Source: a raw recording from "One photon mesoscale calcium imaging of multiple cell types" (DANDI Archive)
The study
One-photon widefield imaging of the dorsal cortex of mice expressing GCaMP6 in one neuron class: excitatory neurons, or PV, SOM or VIP interneurons. Excitatory-line mice were imaged awake and anaesthetised, interneuron lines awake, so that cortex-wide activity can be compared across brain states and cell types.

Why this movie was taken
It is one recording of many, not chosen for its content, and may be uneventful. Mouse SLC11, anaesthetised, GCaMP6 in excitatory neurons; no stimulus or behaviour is recorded. Both hemispheres from above, front at the top; the picture may be mirrored. Left: fluorescence at 470 nm excitation, vessels dark. Right: 470 nm dF/F minus 395 nm dF/F (reference to reduce blood-volume signals), each against the pixel's median in this clip, -3.0% (black) to +3.2% (white), so grey levels are relative to that median. Brighter means more calcium, pooled over many cells; single cells are not resolved. Raw rate 10 Hz per wavelength; 3 frames averaged, giving 200 frames over 0 to 59.7 s. Lightly smoothed, no motion or bleaching correction. Vessel-shaped changes and flicker outside the brain are residual blood or movement signals. Scale not reliably recorded.

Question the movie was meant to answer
How is excitatory-neuron calcium activity distributed across the dorsal cortex over time under anaesthesia, and how do the two hemispheres compare?

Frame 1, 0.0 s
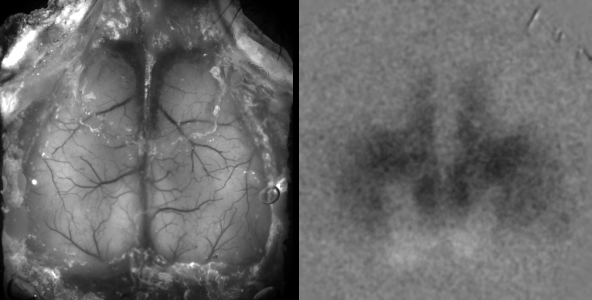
The dorsal cortex lies exposed to view as two hemispheres flanking the superior sagittal sinus, with motor areas toward the front, somatosensory areas in the middle and sides, and visual and retrosplenial areas behind. Its excitatory neurons carry GCaMP6; when they fire, calcium enters through voltage-gated channels and the reporter brightens, so each patch pools the spiking and synaptically driven calcium of many cell bodies and dendrites, weighted toward the upper layers. In other work, anaesthetised cortical networks alternate between depolarised, firing up states and silent down states, coordinated across areas by long-range, callosal and thalamocortical connections. With no stimulus recorded, this clip probes that spontaneous activity and how closely the hemispheres match.

At the start, excitatory populations in central and lateral cortex, probably largely somatosensory, and in a paired strip beside the posterior midline, probably retrosplenial, sit below their clip median in both hemispheres. Posterior cortex, probably visual, is slightly above its median, while much of anterolateral frontal cortex is near it. The near mirror symmetry suggests shared drive, and the low patches ignore the branching vessels, which favours a neuronal origin, although imperfectly removed blood signal could contribute. A widespread down state is a plausible reading, but one frame cannot establish it.

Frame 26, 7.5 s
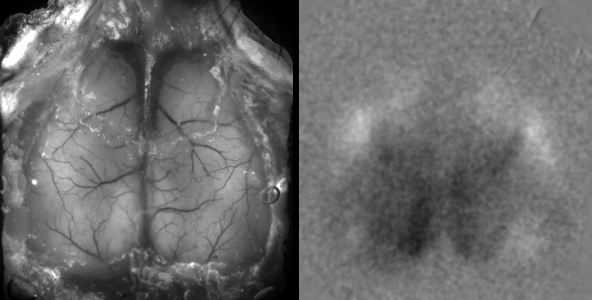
The excitatory network replaces one cortical pattern with another within 0.3-0.6 s, rather than holding the opening one. Paired lateral populations, probably barrel cortex, rise at 0.3 s; probable limb somatosensory and posterior cortex follow at 0.6 s, the limb site stronger on one side. Frontal cortex is low at 0.9 s and posterior cortex, most strongly the probable retrosplenial strips, is deeply low at 1.2 s, yet posterior and parietal cortex is above its median on both sides by 1.5 s and matched anterolateral foci follow at 1.8 s. A reversal this fast suggests renewed firing rather than a change of blood volume, although faint vessel outlines at 1.2 s show that residual blood signal may deepen the lows.

Frontal, probably motor, areas are low together at 5.1 s. A paired band across probable somatosensory-parietal cortex is raised at 6.0-6.3 s, the retrosplenial strips fall deeply at 6.6 s, and by 6.9 s nearly all cortex is low, including the anterolateral margins that become active at 7.5 s. That shared low makes separate activations likelier than one up state travelling from the band to the margins, though slow waves under ketamine/xylazine cross mouse cortex in about 0.16 s (PMC5648115), too fast to follow at this sampling. Callosal or shared thalamic drive probably keeps the hemispheres matched, though imperfectly: one side had a stronger limb focus at 6.3 s, and the other has an unmatched raised posterolateral patch now.

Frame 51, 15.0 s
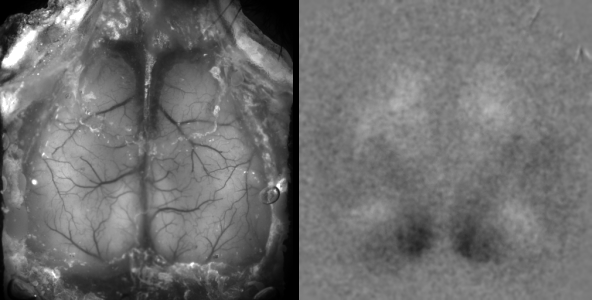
Excitatory populations are switching area by area as well as cortex-wide, so local circuits seem to shape the anaesthetised rhythm. The posterolateral patch reappears, strongest on the same side, at 8.4 s after both sides were low at 8.1 s, posterior cortex rises in both hemispheres at 8.7 s, and the probable retrosplenial strips are deeply low at 9.3 s. A matched pair of central patches, probably limb somatosensory cortex, dips at 9.9 s and then leads a broad activation at 10.5 s, when about three quarters of the cortex is more than 0.5% above its median. The patches stay mildly raised until 11.4 s and dip again from 11.7 to 12.6 s. Recurrent excitation followed by local adaptation could drive such swings, kept in step by callosal or shared thalamic input. Hairs at the edge of the field shift at 10.5 and 14.1 s, so small body movements may accompany the limb activity, but the brain itself does not measurably move.

From 12.9 s calcium rises along both anterolateral margins, strongest at one lateral edge at 13.5-13.8 s. Limb and posterolateral cortex is raised at 14.1 s; then posteromedial patches, probably retrosplenial or medial visual, fall low as medial frontal, probably motor, cortex rises at 14.7-15.0 s. Because limb and posterior activity intervenes, this is not a simple lateral-to-frontal spread. The posterolateral raised patch, unmatched at 7.5 s, now has a weaker partner, so that asymmetry was not fixed.

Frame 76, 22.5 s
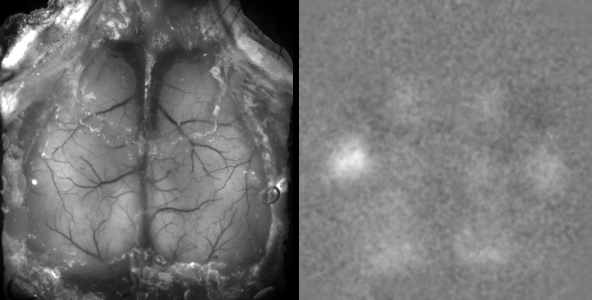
Local excitatory circuits can become active in one hemisphere with little or no response in the other, so callosal or shared thalamic drive does not fully lock the two sides. After a posterior low at 15.6 s, deepest in both retrosplenial strips, a compact population in probable limb somatosensory cortex is strongly active at 16.2 s while its mirror site is slightly low. It is back near its median at 16.5 s and active again, still one-sided, at 17.4 s as calcium rises broadly across both hemispheres, most posterolaterally. The 0.9 s of near-median signal after the first ignition makes it an unlikely direct trigger of the broad activation.

Limb patches remain active at 17.7 s as anterolateral cortex falls, and at 18.6 s frontal and lateral cortex is deeply low on both sides, consistent with a down state after adaptation or synaptic depression; retrosplenial cortex, low at 18.3 and 18.9 s, is spared only in between. Posterior bands return at 19.2 and 20.1 s. A limb-region focus in the other hemisphere appears at 20.7 s, matched anterolateral patches become active at 21.3 s and peak at 21.6 s as posterior cortex falls, and at 21.9 s a strong lateral focus, probably barrel cortex, fires in the second hemisphere alone. At 22.5 s a lateral focus in the first hemisphere has only a weak partner. Local ignition is therefore not confined to one side.

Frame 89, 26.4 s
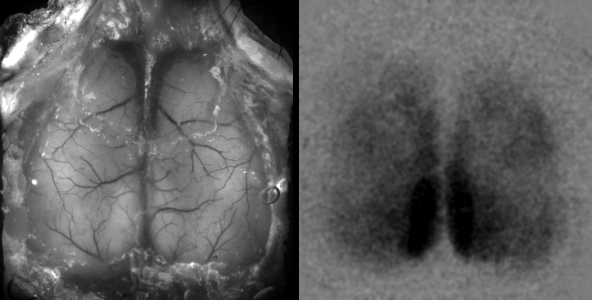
The excitatory network passes from alternating regional states into a cortex-wide low, probably a down state. Matched anterolateral bands, probably motor and anterior somatosensory cortex, are already active at 22.8 s, fade at 23.1 s as lateral cortex falls, and return at 23.4-23.7 s. The retrosplenial strips dip at 24.0 s, and at 24.3 s a lateral focus fires without a partner in the hemisphere that carried the 22.5 s focus. At 24.6 s the bands are strong again and joined by paired posterolateral, probably visual, patches, while the retrosplenial strips drop deeply. At 25.2 s the pattern reverses, with frontal and lateral cortex low and posteromedial cortex near or slightly above median. Retrosplenial populations thus seem to form a partly separate module, here out of phase with frontal and lateral networks.

At 25.8 s calcium is mildly raised in both hemispheres, with a focus in the one opposite the 24.3 s focus. By 26.4 s about 94% of the cortex is more than 0.5% below its median, retrosplenial most. Losing spiking together, perhaps through synaptic depression or thalamic withdrawal, would fit; the fall within about 0.6 s and the area-shaped borders argue against blood signal alone.

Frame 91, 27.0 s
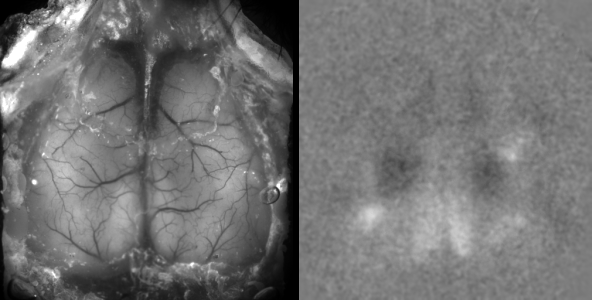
The excitatory network leaves the cortex-wide low abruptly, as expected if a down state gives way to renewed firing. At 26.7 s the low still holds and deepens in frontal, probably motor, cortex, while the retrosplenial strips begin to recover at their anterior ends. By 27.0 s most cortex is back near its median and the retrosplenial strips have swung slightly above theirs, more strongly on one side. So large a rise within about 0.3 s needs fresh calcium entry and is too fast for blood-volume change alone; recurrent excitation, perhaps with thalamic input, probably restarts the network.

Recovery is uneven. Paired central patches, probably limb somatosensory cortex, remain below median, resembling the local dips at 9.9 and 12.6 s. A posterolateral focus in one hemisphere has only a faint partner, and an anterolateral focus in the other has none, so local circuits ignite separately even as the general recovery is shared.

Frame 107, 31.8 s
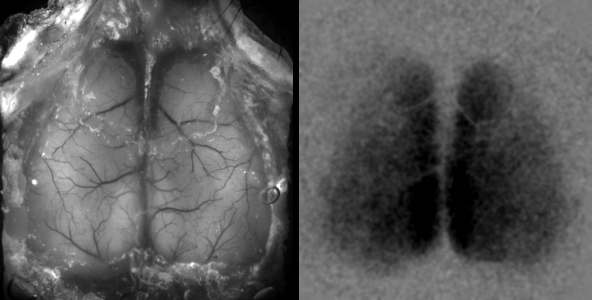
The excitatory network produces the strongest matched activation reported so far, straight out of a widespread low, then falls into further cortex-wide lows. Anterolateral bands are active together at 27.3-27.6 s, and lateral and posterolateral cortex rises unevenly at 28.2-28.5 s. At 29.1 s most cortex is low and the retrosplenial strips are below the display range. Just 0.3 s later paired lateral populations, probably barrel cortex, exceed the display range in both hemispheres, with weaker medial frontal, probably motor, partners, while the strips are still low. Barrel and whisker motor cortex are known to be reciprocally connected, so this may be spontaneous recruitment of that circuit, synchronised by callosal or shared thalamic input. By 29.7 s the strips rise above median while barrel calcium is still high, so retrosplenial activity is delayed here rather than simply opposed.

Nearly all cortex is low at 30.0 s, the barrel sites return weakly at 30.3 s, and at 30.6 s retrosplenial calcium swings to its highest level so far on both sides, waning by 31.2 s. By 31.8 s nearly all cortex is low, deepest retrosplenially, probably a down state as at 26.4 s. The front stretch of the sinus stays near median, placing much of the loss in cortical tissue, although farther back the sinus darkens with its flanks and pale vessel outlines show that blood correction is incomplete.

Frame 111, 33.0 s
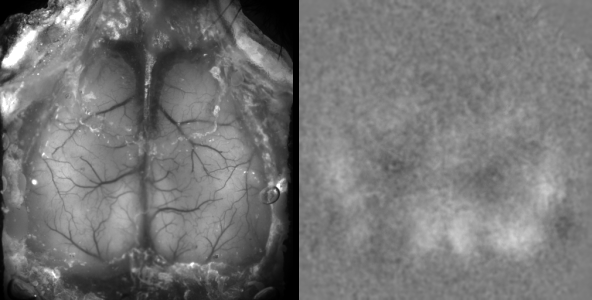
The excitatory network leaves this down state in a front-to-back order, unlike the nearly simultaneous recovery at 27.0 s. By 32.1 s anterolateral, probably motor, cortex is at or slightly above its median while posterior cortex stays deeply low. By 32.4 s posterior cortex is near its median, frontal cortex has slipped back below, and the probable limb somatosensory patches are the lowest sites. A brief pulse of firing may spread backward through corticocortical connections; in mice under ketamine/xylazine slow waves do run from somatomotor to visual cortex, but within about 0.16 s (PMC5648115). Staggered thalamic input could give the same order.

By 32.7 s retrosplenial populations rise slightly above median on both sides while flanking, probably visual, cortex dips again, and a lateral focus appears in one hemisphere. At 33.0 s that focus has a mirror partner, probably in barrel cortex, and a strong visual focus in the same hemisphere has little or no partner. The limb patches are nearly back, late as at 27.0 s. Lateral and retrosplenial populations are raised together, as at 29.7 s, so their opposition is not fixed.

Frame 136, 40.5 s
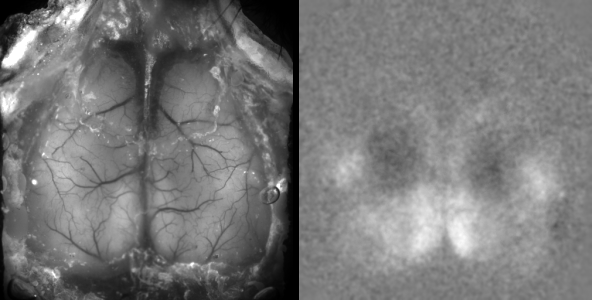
The excitatory network runs through repeated local activations and posterior lows rather than settling near its median. Lateral cortex is low on both sides at 34.2 s, matched anterolateral populations become active at 34.5 s, and the paired limb somatosensory patches peak strongly at 34.8-35.1 s. By 35.4 s the retrosplenial strips fall furthest, with medial frontal and visual cortex also low, probably a down state; the limb patches stay near their median, probably as the tail of their own activation. Hairs at the field edge shift at 35.1 s, so a small movement may accompany that limb activity.

Matched barrel foci follow at 36.3 s, a posteromedial low at 36.9 s and paired lateral somatosensory activation at 37.5 s; frontal cortex is then low and posterior cortex raised at 37.8 s. A sharp-edged retrosplenial-visual low at 38.4 s, with retrosplenial cortex below the display range, precedes lateral activation at 38.7 s. One-sided ignition persists: a weak lateral focus in one hemisphere at 38.1 s and a strong somatosensory focus in the other at 39.3 s, with only a faint partner and gone by 39.6 s. At 40.5 s retrosplenial and adjoining visual populations are strongly active with matched barrel foci, while the limb patches are low. Limb circuits may therefore lag the posterior rhythm, although separate thalamic drive could also set them apart.

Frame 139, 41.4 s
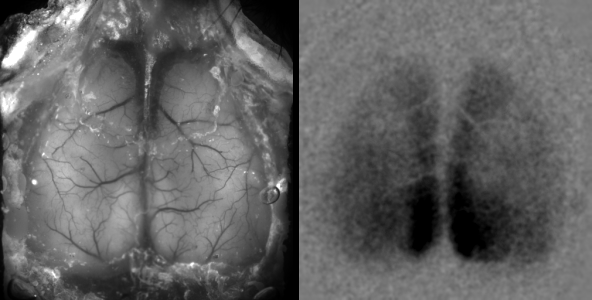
The excitatory network completes a back-to-front cycle of activation followed by shutdown, the clearest single sequence so far. As retrosplenial calcium falls at 40.8 s, the limb patches rise above median and calcium is modestly raised across both hemispheres. By 41.1 s activity has contracted to paired anterolateral somatosensory populations, stronger on one side, while retrosplenial and visual cortex is already low. By 41.4 s nearly all cortex is low, with retrosplenial strips below the display range and the side that was more active last least depressed in somatosensory cortex.

Silence following in roughly the same order as activation suits a travelling up state that ends through local adaptation or synaptic depression, although staggered thalamic input could mimic it. The limb patches' late rise supports a lag behind the posterior populations. This direction opposes the front-to-back recovery at 32.1 s, so no fixed pacemaker is needed. Pale vessel outlines mean residual blood signal may exaggerate the low.

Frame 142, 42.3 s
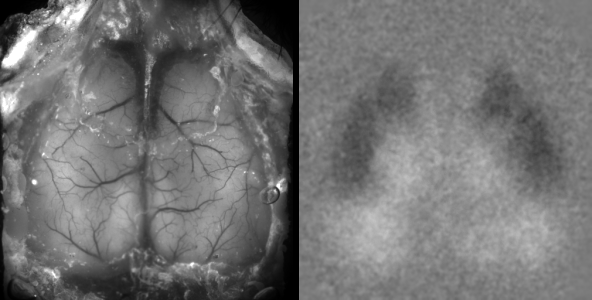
The excitatory network restarts from the front, and activity then shifts backward across both hemispheres within about 0.6 s. At 41.7 s paired anterolateral bands, probably motor and anterior somatosensory cortex, rise well above median while retrosplenial and visual populations remain deeply low. By 42.0 s posterior cortex is back near its median and the anterolateral bands are already falling. At 42.3 s those bands are clearly low, while central, probably limb somatosensory-parietal, and posterolateral, probably visual, populations are raised on both sides, with retrosplenial cortex only near its median.

This repeats the front-to-back order seen at 32.1 s and could be an up state spreading corticocortically, though staggered thalamic drive remains possible. Anterolateral populations were among the last active before the low, yet they fire first afterwards, so time needed to recover from adaptation or depression cannot alone set the order; higher local excitability may contribute. The limb patches do not lag posterior cortex here, so their lag is not a fixed feature.

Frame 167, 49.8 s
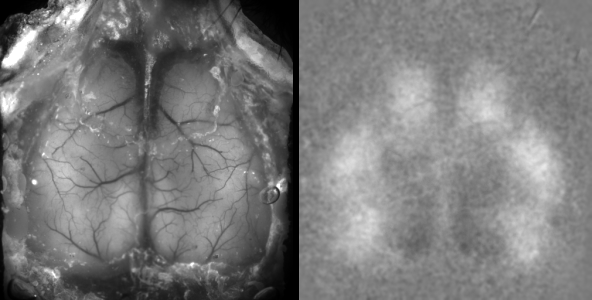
The excitatory network enters a run of cortex-wide highs separated by posterior lows. Matched frontal and anterolateral bands are active at 42.6-42.9 s as retrosplenial cortex falls deeply; by 43.5 s only paired lateral somatosensory populations remain clearly low. The probable limb patches then become strongly active on both sides from 43.8 s, peak at 44.1-44.4 s and persist at 44.7 s, showing that sites that often dipped or lagged can also lead, and posterior cortex drops below the display range by 45.3 s.

Calcium is high across about 94% of the cortex at 46.2 s, most in anterolateral, probably somatosensory, bands. Hairs at the field edge shift most then, so a body twitch or lighter anaesthesia is possible; the brain itself does not measurably move and tissue-free margins change far less, so motion alone cannot explain the rise. Posterior populations quieten first: the retrosplenial strips are below the display range again by 47.1 s, frontal and lateral cortex is active at 47.4 s, and nearly all cortex is high once more at 47.7 s. A regional dip at 48.6 s is followed by a third high at 48.9-49.2 s. Adaptation after each shared up state could pace this alternation. At 49.8 s medial frontal, lateral and posterolateral populations are active around a centre that has only returned near its median, so the opposition of 24.6 s is not repeated.

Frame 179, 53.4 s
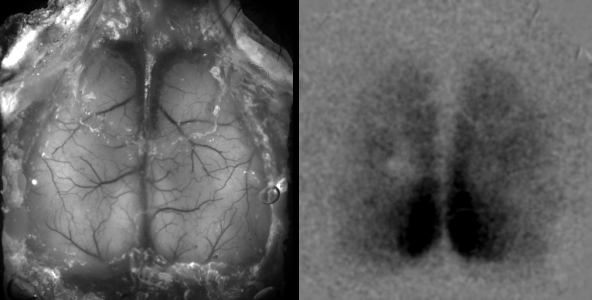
The excitatory network repeats the posterior-to-central activation seen at 40.5 s, then shuts down. At 50.1 s retrosplenial calcium rises strongly while frontal and lateral populations are still raised, so nearly all cortex is high together; by 50.4 s lateral populations have fallen and posteromedial cortex remains active, with one lateral focus remaining. At 51.0 s a matched band across visual and retrosplenial cortex is active; by 51.6 s the limb patches peak strongly, stronger on one side, with adjoining parietal-visual cortex high. Anterolateral cortex is low by then, perhaps still refractory after its earlier firing, which could stop a travelling up state, although staggered thalamic drive would look similar.

Retrosplenial strips are low by 52.2 s while limb patches remain modestly raised, again fitting silence in the order of activation. A weaker activation of central-posterior cortex follows at 52.8 s, possibly limited by synaptic depression. By 53.4 s nearly all cortex is low, retrosplenial below the display range, probably a down state; the limb site that peaked highest is least depressed, perhaps from lingering calcium or GCaMP6 decay.

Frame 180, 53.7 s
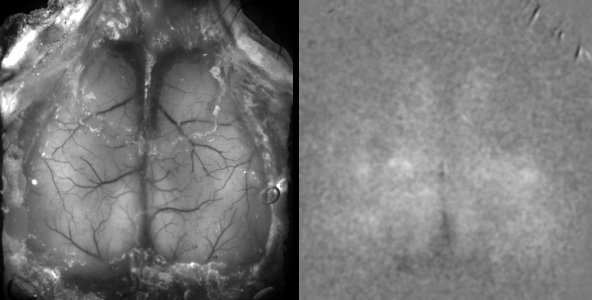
The excitatory network leaves this down state almost everywhere at once: within about 0.3 s the retrosplenial populations climb from below the display range to near or slightly above their median in both hemispheres, and most other cortex recovers too. As at 27.0 s, such a rise needs fresh calcium entry, probably from renewed recurrent firing with or without thalamic drive. The front-to-back order at 32.1 and 41.7 s is not seen; either recruitment was nearly synchronous or it spread within one sample.

The recovery is broad but mild, strongest in central and posterolateral cortex, with the far posterior margin slightly low. The limb site least depressed at 53.4 s now carries a compact double focus without an equal mirror partner, while the other hemisphere has a more lateral raised patch. Because that limb site rises again, lingering calcium alone cannot explain its relative elevation; higher local excitability is possible. Movement signal outside the brain may add slightly to the uniform component.

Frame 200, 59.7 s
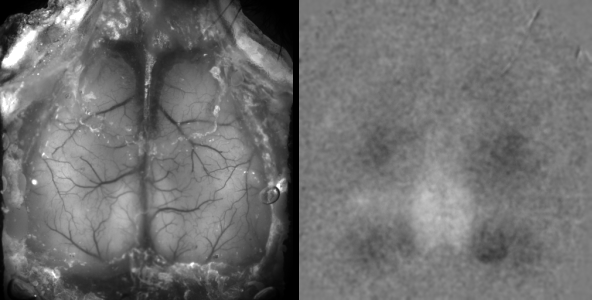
The excitatory network falls back into a posterior low, then alternates rapidly between regional patterns as the clip ends. Calcium is still mildly raised at 54.0 s, but by 54.6 s retrosplenial cortex is again below the display range on both sides while paired anterolateral foci are raised, so the recovery was brief. By 55.8 s lateral bands, probably somatosensory, are strongly active with the posterior retrosplenial tips, showing that these populations can also fire together, and at 56.4 s posterior cortex is broadly raised with retrosplenial calcium at its highest so far.

Limb-parietal and visual populations are raised at 56.7 and 58.8 s, each time with a posterior visual focus stronger in the same hemisphere, as also at 44.1 s, which suggests a recurrently excitable local circuit. At 57.9 s compact somatosensory foci ignite together on both sides, close to the sites that fired one-sidedly at 16.2 and 39.3 s, so these circuits are not always uncoupled. Lateral bands are strongly active at 58.2 s while retrosplenial cortex dips; retrosplenial cortex is high at 58.5 s, deeply low with visual cortex at 59.4 s, and raised again at 59.7 s as limb and visual cortex is slightly low. Adaptation after firing could drive this alternation, though thalamic switching could too, and faster cycles may be missed. The final raised patch also covers the sinus, so scattered light or residual blood signal probably contributes.

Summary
Under anaesthesia, excitatory populations across the dorsal cortex changed pattern within 0.3-0.6 s, while cortex-wide and retrosplenial calcium rose and fell about once every 0.9 s, consistent with up and down states sustained by recurrent excitation and thalamic input and ended perhaps by adaptation or synaptic depression. Early activity was more regional; swings grew after about 24 s and mean calcium crept up after 42 s, possibly from lighter anaesthesia or slow blood or illumination drift. Cortex-wide lows, deepest in retrosplenial cortex, included 26.4, 30.0, 31.8, 41.4 and 53.4 s, with posterior lows at 38.4, 45.3, 47.1 and 54.6 s. Most cortex recovered within one 0.3 s sample at 27.0 and 53.7 s, but from front to back at 32.1-32.4 and 41.7-42.3 s. Barrel populations activated strongly on both sides at 29.4 s, straight out of a low. Activity passed from posterior to anterolateral cortex at 40.5-41.1 s before shutdown, and limb patches peaked at 44.1-44.4 and 51.6 s. Nearly all cortex was high at 46.2, 47.7 and 49.2 s. Hairs at the field edge shifted during several limb activations, suggesting small movements, but the brain stayed still. Area names are inferred from position.

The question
Largely answered for this clip. Excitatory activity was neither uniform nor fixed: it shifted among frontal, lateral somatosensory, limb, visual and retrosplenial populations, interrupted by cortex-wide lows. The hemispheres matched closely: left-right correlations were 0.88 (barrel) to 0.99 (retrosplenial), and individual maps correlated with their mirror image at a median of 0.78, against about zero for mismatched times. Callosal or shared thalamic drive would predict this; in awake mice, silencing callosal terminals lowers barrel-to-barrel correlation (PMC8253780). Matching was incomplete: foci at 16.2, 21.9, 24.3 and 33.0 s had little or no active partner. In an awake clip of the same mouse, maps 0.6 s apart stayed correlated (0.59, against near zero here), but two other anaesthetised mice also changed more slowly, so the fast turnover is not a general mark of anaesthesia. Each value is relative to the pixel's own median, so areas cannot be ranked by absolute activity; residual blood signal remains, and cycles near or below 0.6 s are blurred or missed.

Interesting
1. Retrosplenial populations fell deepest in shared lows and sometimes opposed lateral or frontal networks (24.6, 30.6, 58.2 s), but over the clip they moved the same way far more often: with barrel cortex in 52 samples against 7 opposed, with anterolateral cortex in 51 against 21. They tracked visual cortex best. They may form a partly separate posterior module that is usually coupled. Confidence is moderate, since midline blood signal could deepen the lows. Test with better haemodynamic correction and retrosplenial electrodes.

2. Strong foci arose in one hemisphere with weak or no partners (16.2, 21.9, 24.3, 39.3 s), on both sides of the brain, yet sites close to two of them fired together at 57.9 s. Local recurrent circuits may ignite without always recruiting callosal targets. Confidence is high for the asymmetry, low for its cause. Test by mapping foci across recordings and silencing callosal axons.

3. Recovery from lows ran front to back at 32.1 and 41.7 s, but seemed nearly simultaneous at 27.0 and 53.7 s. Limb patches tended to follow retrosplenial, visual and barrel cortex by about 0.3 s. Under ketamine/xylazine, slow waves cross mouse cortex from front to back in about 0.16 s (PMC5648115), so single-sample recoveries could hide an order. Confidence is low to moderate at 0.3 s sampling. Test with faster imaging, paired thalamic recordings and focal optogenetic triggering.

4. Edge hairs shifted as limb patches peaked (10.5, 14.1, 35.1, 46.2 s), with limb calcium about 1.4% above its local level. Twitches could drive limb cortex, or cortical bursts could drive twitches. Confidence is moderate for the association, low for direction. Test with body video and electromyography.

